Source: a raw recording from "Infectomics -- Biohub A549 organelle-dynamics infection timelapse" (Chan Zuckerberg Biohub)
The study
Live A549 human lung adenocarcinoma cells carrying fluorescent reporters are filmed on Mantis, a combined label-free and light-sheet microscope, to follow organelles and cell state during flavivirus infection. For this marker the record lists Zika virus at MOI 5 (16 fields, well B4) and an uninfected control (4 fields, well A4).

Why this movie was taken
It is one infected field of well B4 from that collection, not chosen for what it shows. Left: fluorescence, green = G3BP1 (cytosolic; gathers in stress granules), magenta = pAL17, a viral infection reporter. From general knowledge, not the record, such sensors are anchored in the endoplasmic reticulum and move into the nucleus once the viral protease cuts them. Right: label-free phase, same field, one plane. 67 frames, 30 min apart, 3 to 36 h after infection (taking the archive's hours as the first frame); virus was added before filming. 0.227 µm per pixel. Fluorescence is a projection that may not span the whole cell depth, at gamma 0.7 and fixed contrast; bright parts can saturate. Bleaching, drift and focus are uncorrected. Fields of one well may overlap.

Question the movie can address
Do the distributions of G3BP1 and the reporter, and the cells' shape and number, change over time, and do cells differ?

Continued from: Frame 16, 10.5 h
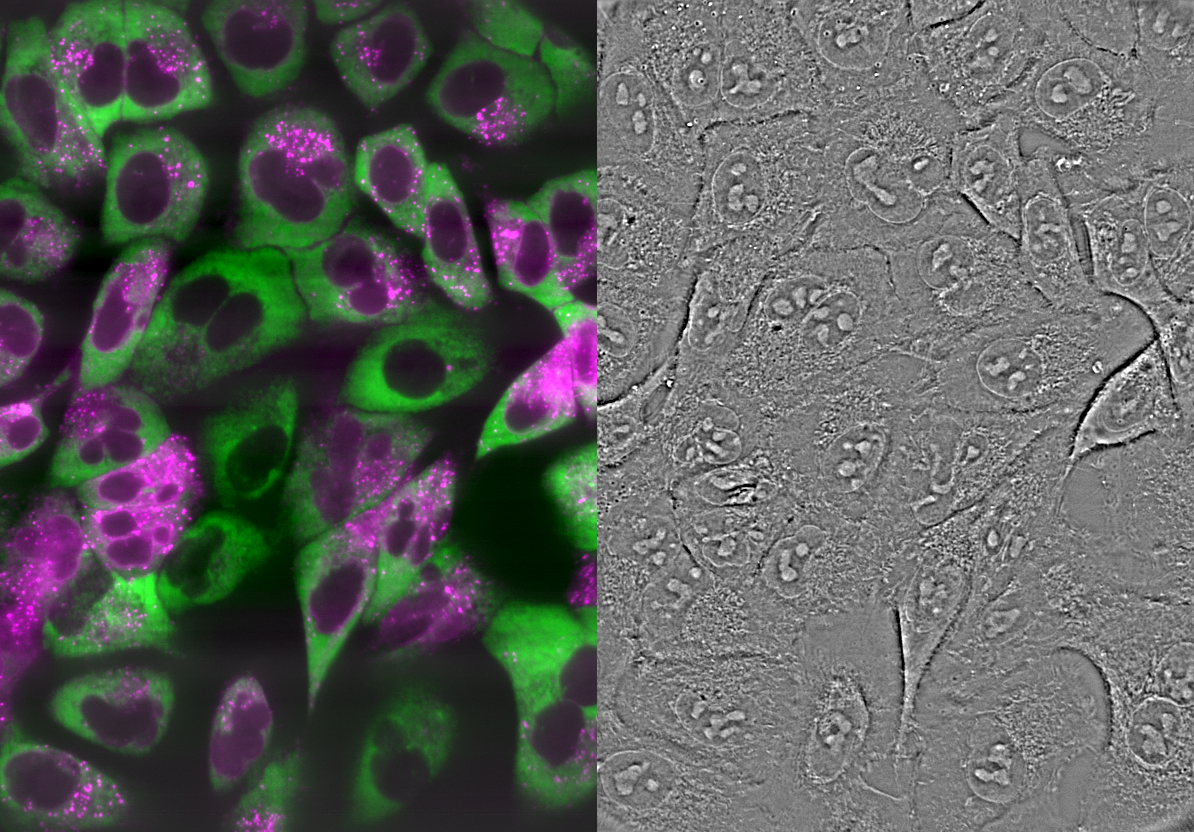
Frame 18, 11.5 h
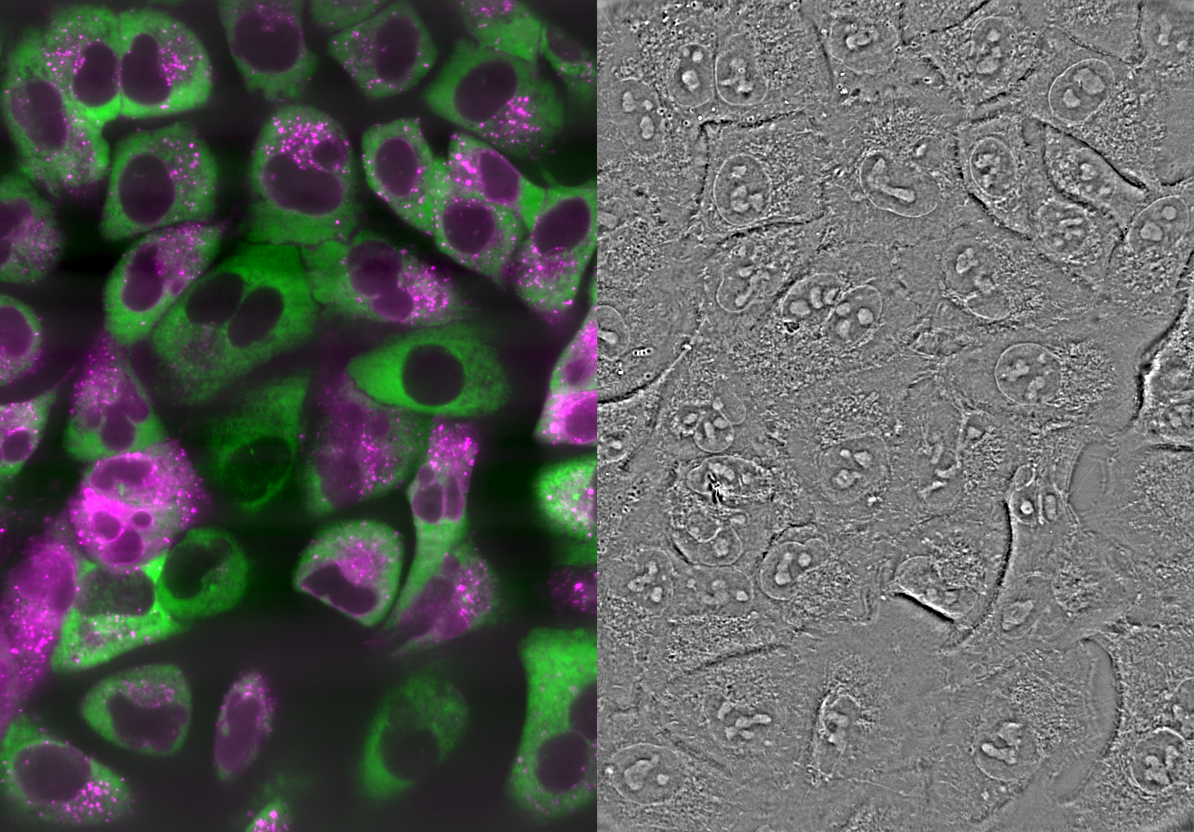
The wedge-shaped cell that had drawn out a thin tail now releases its rear. By 11.0 h the tail has mostly collapsed into a rounded body with a fine strand below, and by 11.5 h the cell is a half-disc with a curved edge facing the many-lobed cell. Its nucleus hardly travels but becomes kidney-shaped against the straight rear edge, probably pressed there by actomyosin contraction. Reporter gathers in the nuclear hollow, perhaps ER and vesicles crowded around the centrosome. The nucleus stays dark, so this is not evidence of cleavage.

The many-lobed neighbour narrows and parts from it, carrying reporter puncta ahead of its nuclei and leaving a G3BP1-rich tail. The fast migrant draws in its rear as it moves partly out of view, and a reporter-rich cell near the upper right squeezes between neighbours. The slender cell on the left spreads out again.

G3BP1 remains smooth, and nuclei show no clear reporter gain.

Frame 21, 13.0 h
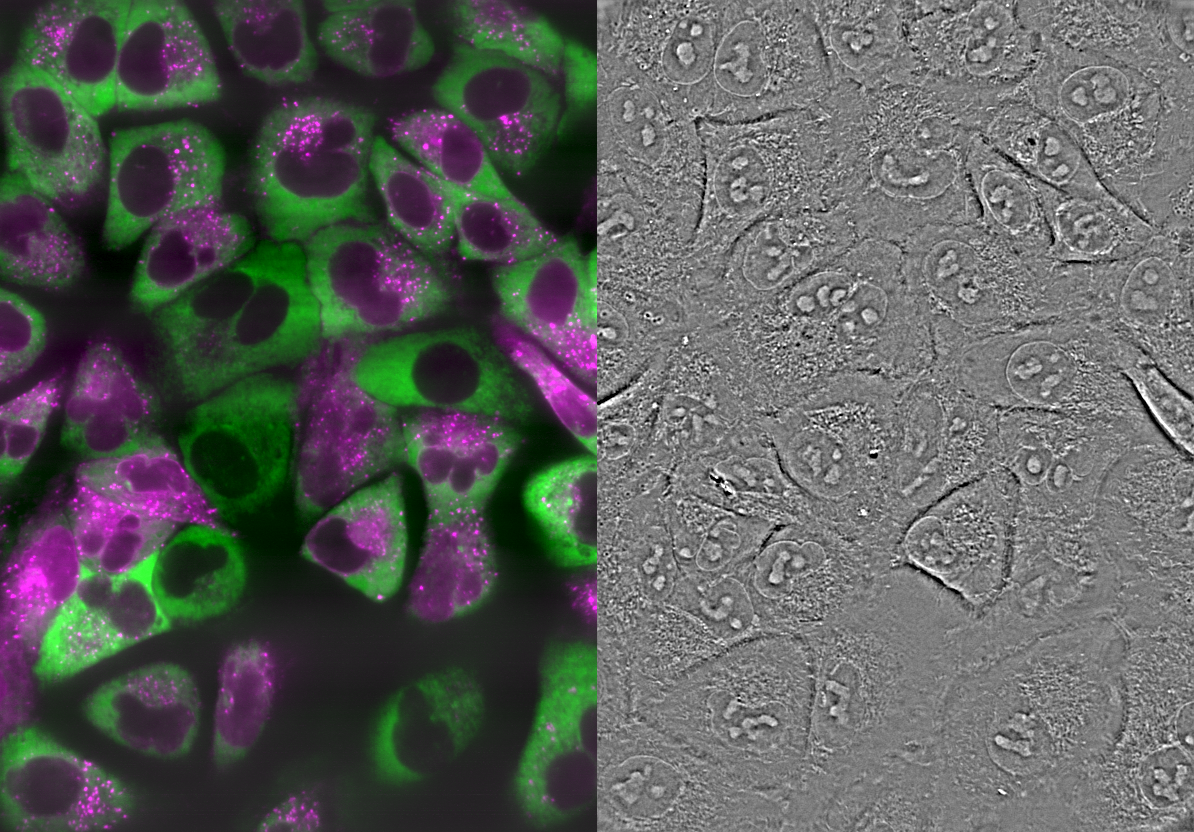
The half-disc cell reorients internally. Its kidney-shaped nucleus swings from the straight rear edge to the side by 12.0 h, and the reporter-rich hollow turns with it. By 13.0 h the cell is triangular, with a compact nucleus in one corner. The coordinated turn fits a nucleus linked to the centrosome and microtubules, and suggests that it was not firmly pinned at the old rear edge.

The many-lobed neighbour stops elongating and spreads beneath the G3BP1-rich cell. Its stacked nuclear lobes fan out as the cell widens, probably following cytoskeletal tension rather than dividing anew. The fast migrant moves partly back into view as a thin spindle, so its run was not one-way.

Reporter dims and looks more punctate in the bright daughters on the left as they flatten, consistent with thinner cytoplasm. Two nuclei deserve watching: one near the right edge looks slightly brighter, and one in a reporter-rich cell at the left edge is now evenly filled and no longer darker than much of its cytoplasm. Both cells have bright cytoplasm, so cleavage remains unproven. G3BP1 stays smooth.

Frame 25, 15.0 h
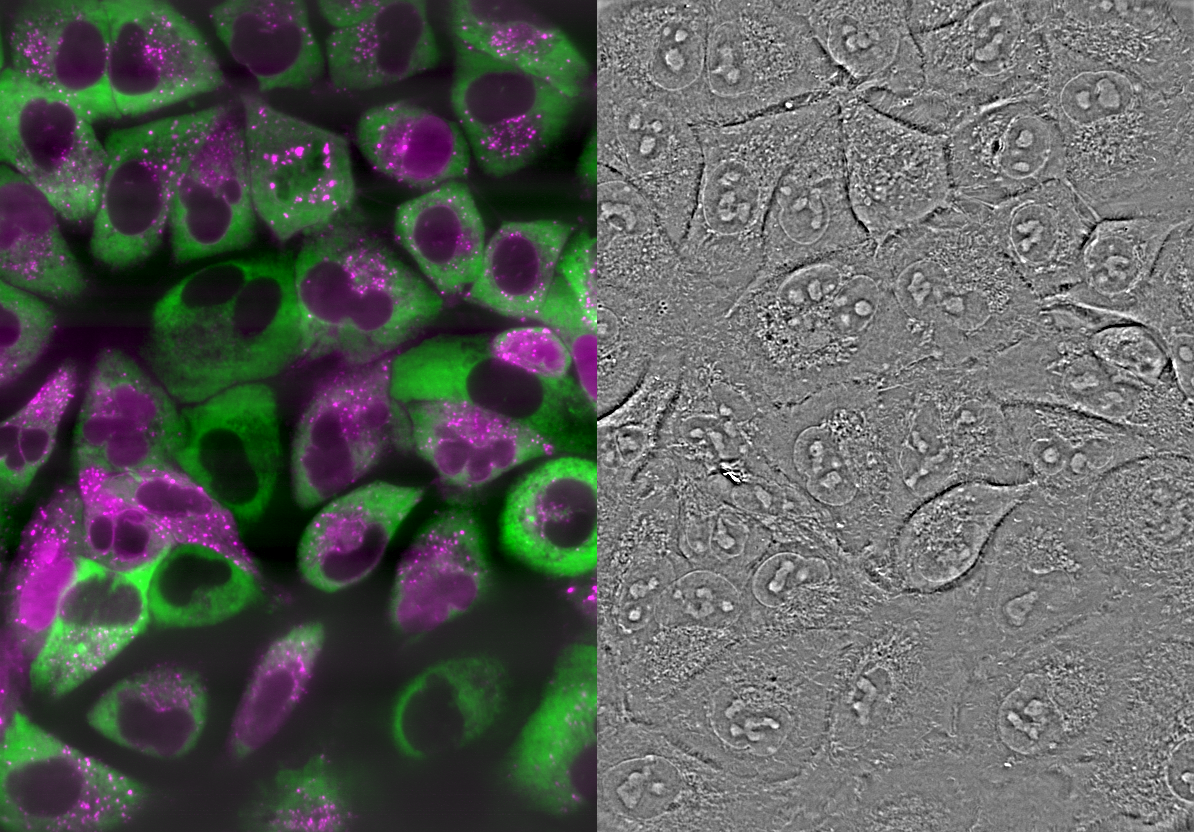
At least four nuclei now gain reporter convincingly, the first good sign of viral protease activity here. The cell near the right edge whose nucleus looked slightly brighter at 13.0 h fills it evenly by 14.0 h, above its own cytoplasm, while G3BP1 stays excluded. That exclusion argues against envelope rupture. The left-edge nucleus also brightens from 13.5 h and stands out smoothly by 14.5 h. A neighbour to the upper left of the right-edge cell follows by 15.0 h, and so does the three-lobed nucleus below the central cell with two nuclei, at about 1.4 times its nearby cytoplasm. The fast migrant's nucleus also brightens at 14.0 h, but the cell then contracts into a thick oval, so its thickness confuses the reading. In dengue-infected cells a similar ER-anchored reporter begins to move at about 8 h (PMC9640912). Most other nuclei remain dark, so cells differ in timing or infection.

The large upper-centre cell keeps its nucleus until 14.5 h, then loses it by 15.0 h: nucleoli vanish, G3BP1 enters the centre and reporter clumps around darker patches, probably condensed chromosomes. This fits mitotic entry, not cleavage.

G3BP1 shows no convincing stress granules, even in the reporter-positive cells.

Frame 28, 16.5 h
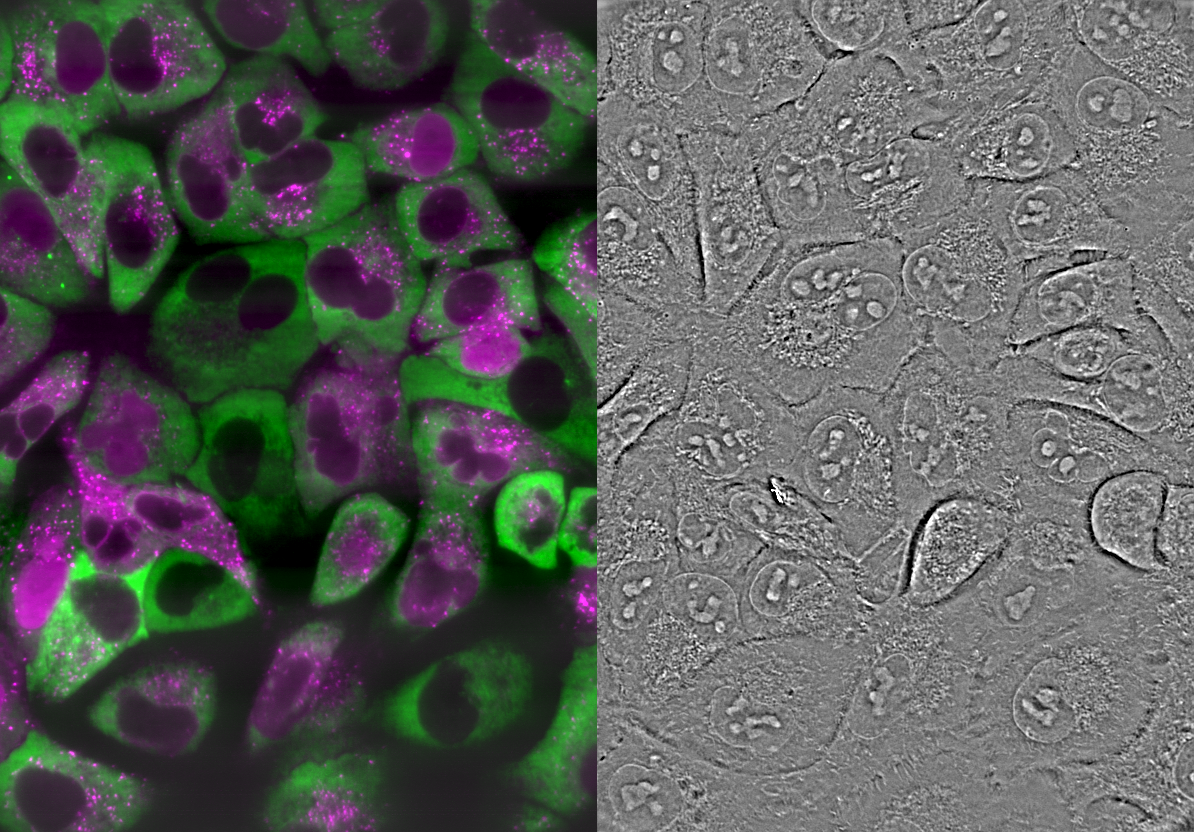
The first stress-granule-like G3BP1 condensates appear while division continues. In a cell at the left edge, above the gap, G3BP1 is smooth at 15.0 h but forms a few bright cytoplasmic spots by 15.5 h, separate from reporter puncta, and they are still there at 16.5 h. Translation has probably stalled in that cell, whose nucleus also holds reporter at about the level of its cytoplasm.

The upper-centre cell was indeed in mitosis: it draws in by 15.5 h, with reporter clumps at opposite ends, and makes two daughters by 16.0 h. By 16.5 h both have spread, with G3BP1 excluded from their nuclei and reporter puncta clustered on the sides away from each other, probably where ER and vesicles gather around each centrosome. The G3BP1-rich cell at the right edge rounds around a dark metaphase plate at 15.5 h and is two daughters by 16.5 h; its bright G3BP1 stays smooth, which suggests thickness.

The reporter-rich cell on the right, probably the fast migrant, now shows a nucleus evenly filled with reporter, supporting cleavage that its contracted shape had obscured. The upper-left cell's nucleus also rises above its cytoplasm by 16.5 h, while most others remain dark.

The formerly triangular cell becomes a thick oval and its nuclear outline disappears, perhaps mitotic entry or simply contraction.

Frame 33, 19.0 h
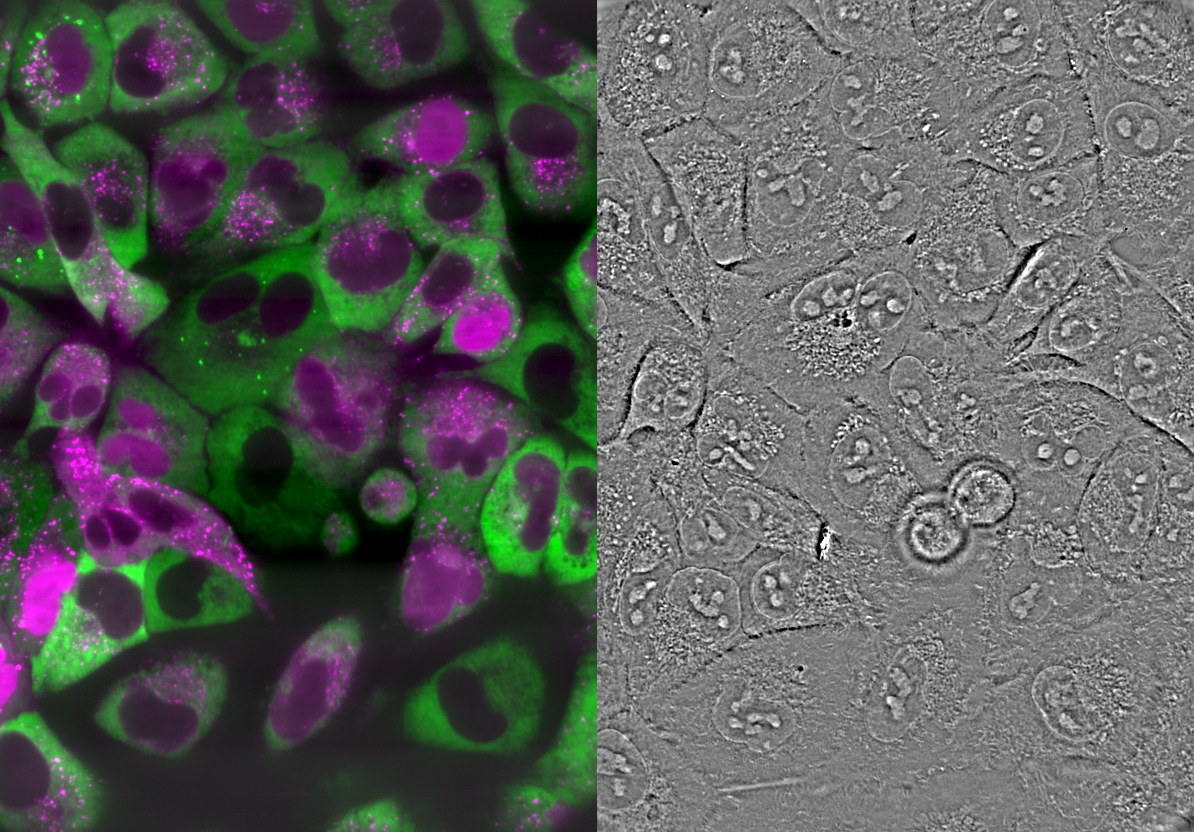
More cells now assemble stress-granule-like G3BP1 condensates, the most extensive so far. In the large G3BP1-rich cell with two nuclei near the centre, a different cell from the long migrant, G3BP1 is smooth at 16.5 h but gathers into many cytoplasmic spots by 17.0 h, separate from reporter puncta. They persist through 18.5 h and are fewer and dimmer by 19.0 h, as if dissolving. Stalled translation is the likely cause, perhaps through PKR sensing viral RNA, but other stress is possible. This cell carries too little reporter for its dark nuclei to exclude infection.

Elsewhere granules and protease activity meet in the same cells. The upper-left cell forms granules at 17.0 h just as its nucleus gains reporter, reaching about 1.7 times its cytoplasm by 19.0 h. The cell with the three-lobed, reporter-filled nucleus shows a few spots by 18.0 h. The very brightest nuclei, on the right, still belong to cells without obvious granules.

The thick oval cell shows a distinct nucleus-like dark area at 17.0 h, so its earlier contraction probably preceded envelope breakdown. It rounds by 17.5 h and splits into two spheres by 18.5 h, supporting division. The right-edge daughters flatten, and one nucleus now holds more reporter than its cytoplasm.

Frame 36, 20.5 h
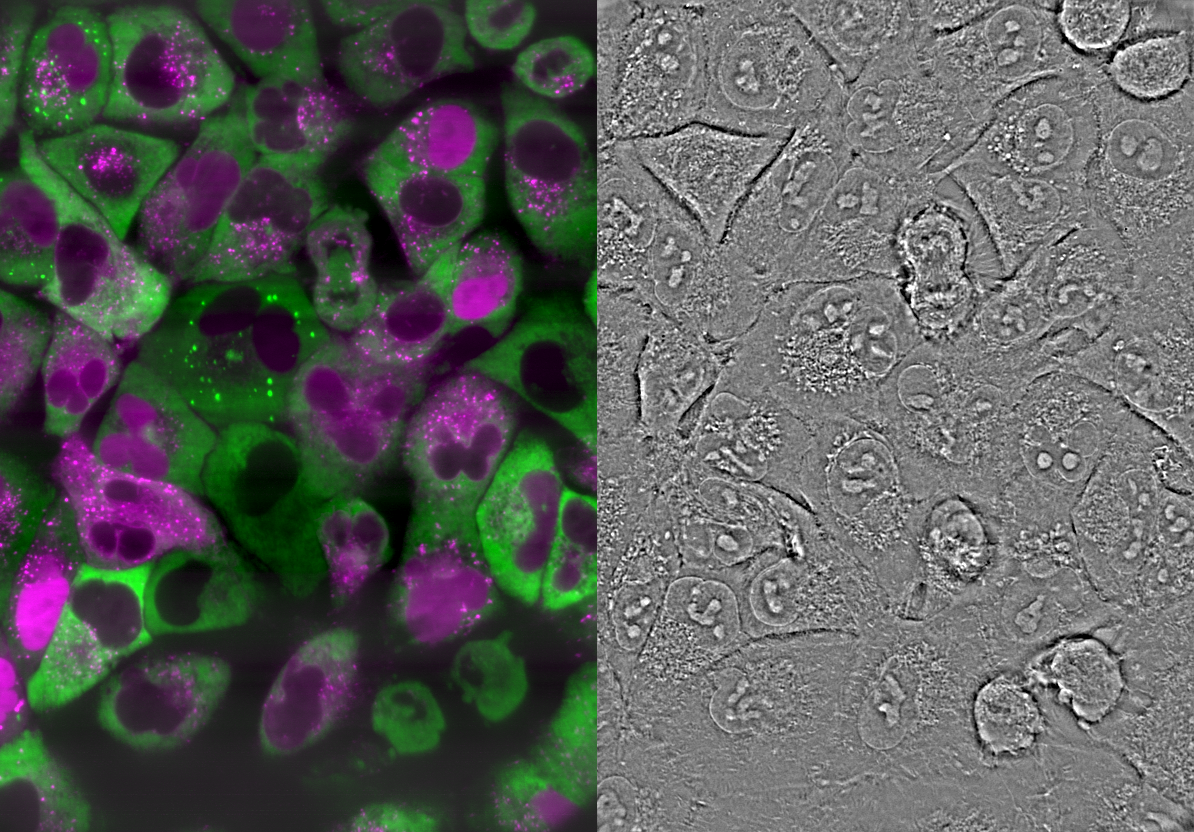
Stress granules return in the central G3BP1-rich cell with two nuclei, so their fading at 19.0 h was a pause rather than a final recovery. Only a few spots remain through 19.5 h, more appear by 20.0 h, and by 20.5 h many bright ones dot the cytoplasm. In interferon-treated cells infected with hepatitis C virus, granules oscillate as eIF2α is phosphorylated and GADD34 helps reverse the block (PMC4996823); something similar is possible here. The upper-left cell keeps its granules while its nucleus fills with reporter to about 2.5 times the nearby cytoplasm, so protease activity does not by itself abolish them. The brightest nuclei still belong to cells without obvious granules.

Mitosis continues beside these cells. The lower-right cell loses its nucleus by 19.5 h, forms a metaphase plate by 20.0 h and has two daughters by 20.5 h. Above the binucleate cell, another goes from a visible nucleus at 19.5 h to an hourglass-shaped anaphase or telophase by 20.5 h, with reporter-bearing membranes kept off its chromosomes.

The two spheres become one body with two nuclear lobes, perhaps failed cytokinesis, although overlapping daughters remain possible.

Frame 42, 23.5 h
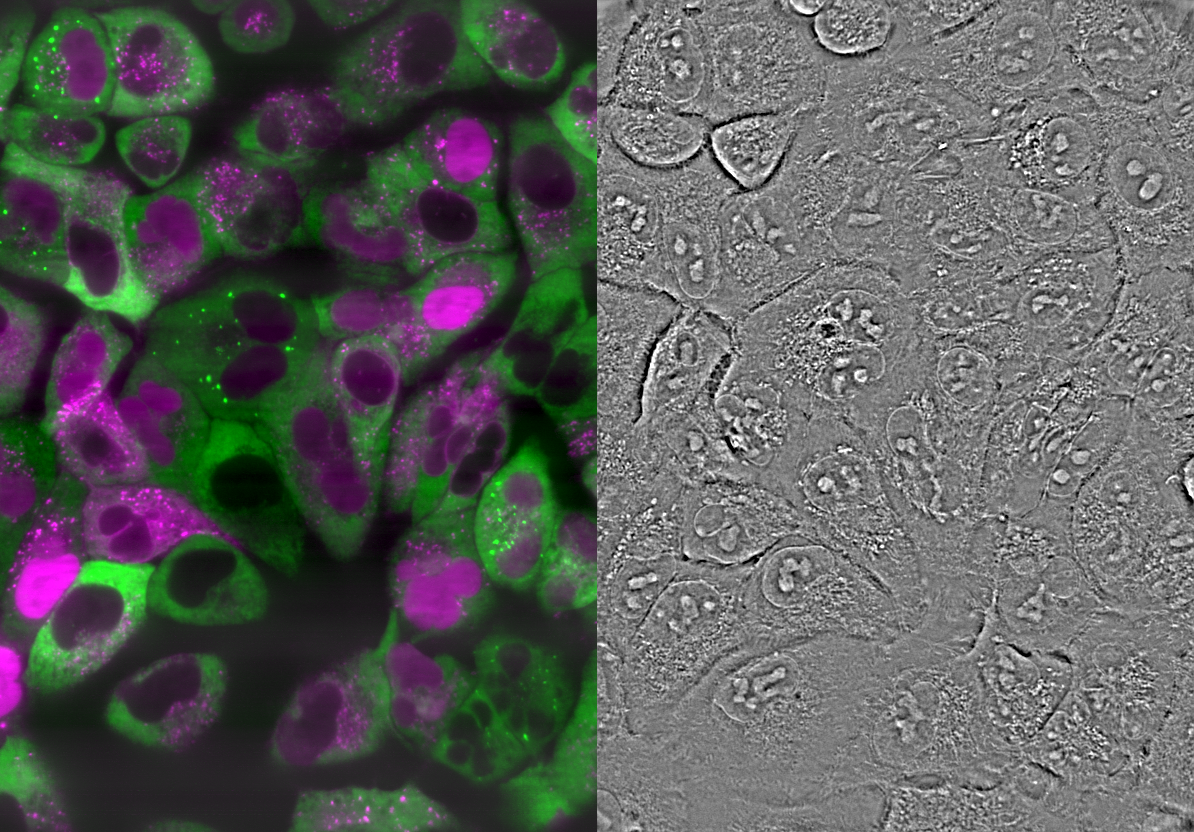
The cells combine continued division with lasting, uneven translational stress. In the central G3BP1-rich cell with two nuclei, granules persist throughout, varying in number and moving outward by 23.5 h, so this is no longer a clean on–off cycle. The upper-left cell keeps its granules, and similar spots appear in the G3BP1-rich daughters at the right edge and in the flattened lower-right daughters. Except in the two G3BP1-rich cells with little reporter, these granules sit beside nuclei clearly above their cytoplasm in reporter; the very brightest nuclei still lack them.

The body with two nuclear lobes proves to be two cells: a long one and a round one lie side by side at 21.0 h, overlap, then part by 22.5 h and migrate in opposite directions, so cytokinesis had not failed. The upper-left triangular cell rounds by 21.0 h and has two daughters by 22.0 h; a right-edge cell rounds and divides by 22.5 h. Several daughters rebuild multilobed nuclei, suggesting uneven segregation, which uninfected A549 cells show too.

The hourglass cell's daughters hold more reporter in their nuclei than in nearby cytoplasm by 23.5 h while G3BP1 stays out. Uninfected cells of the same experiment rarely do this, which supports cleavage, perhaps before mitosis with re-import afterwards.

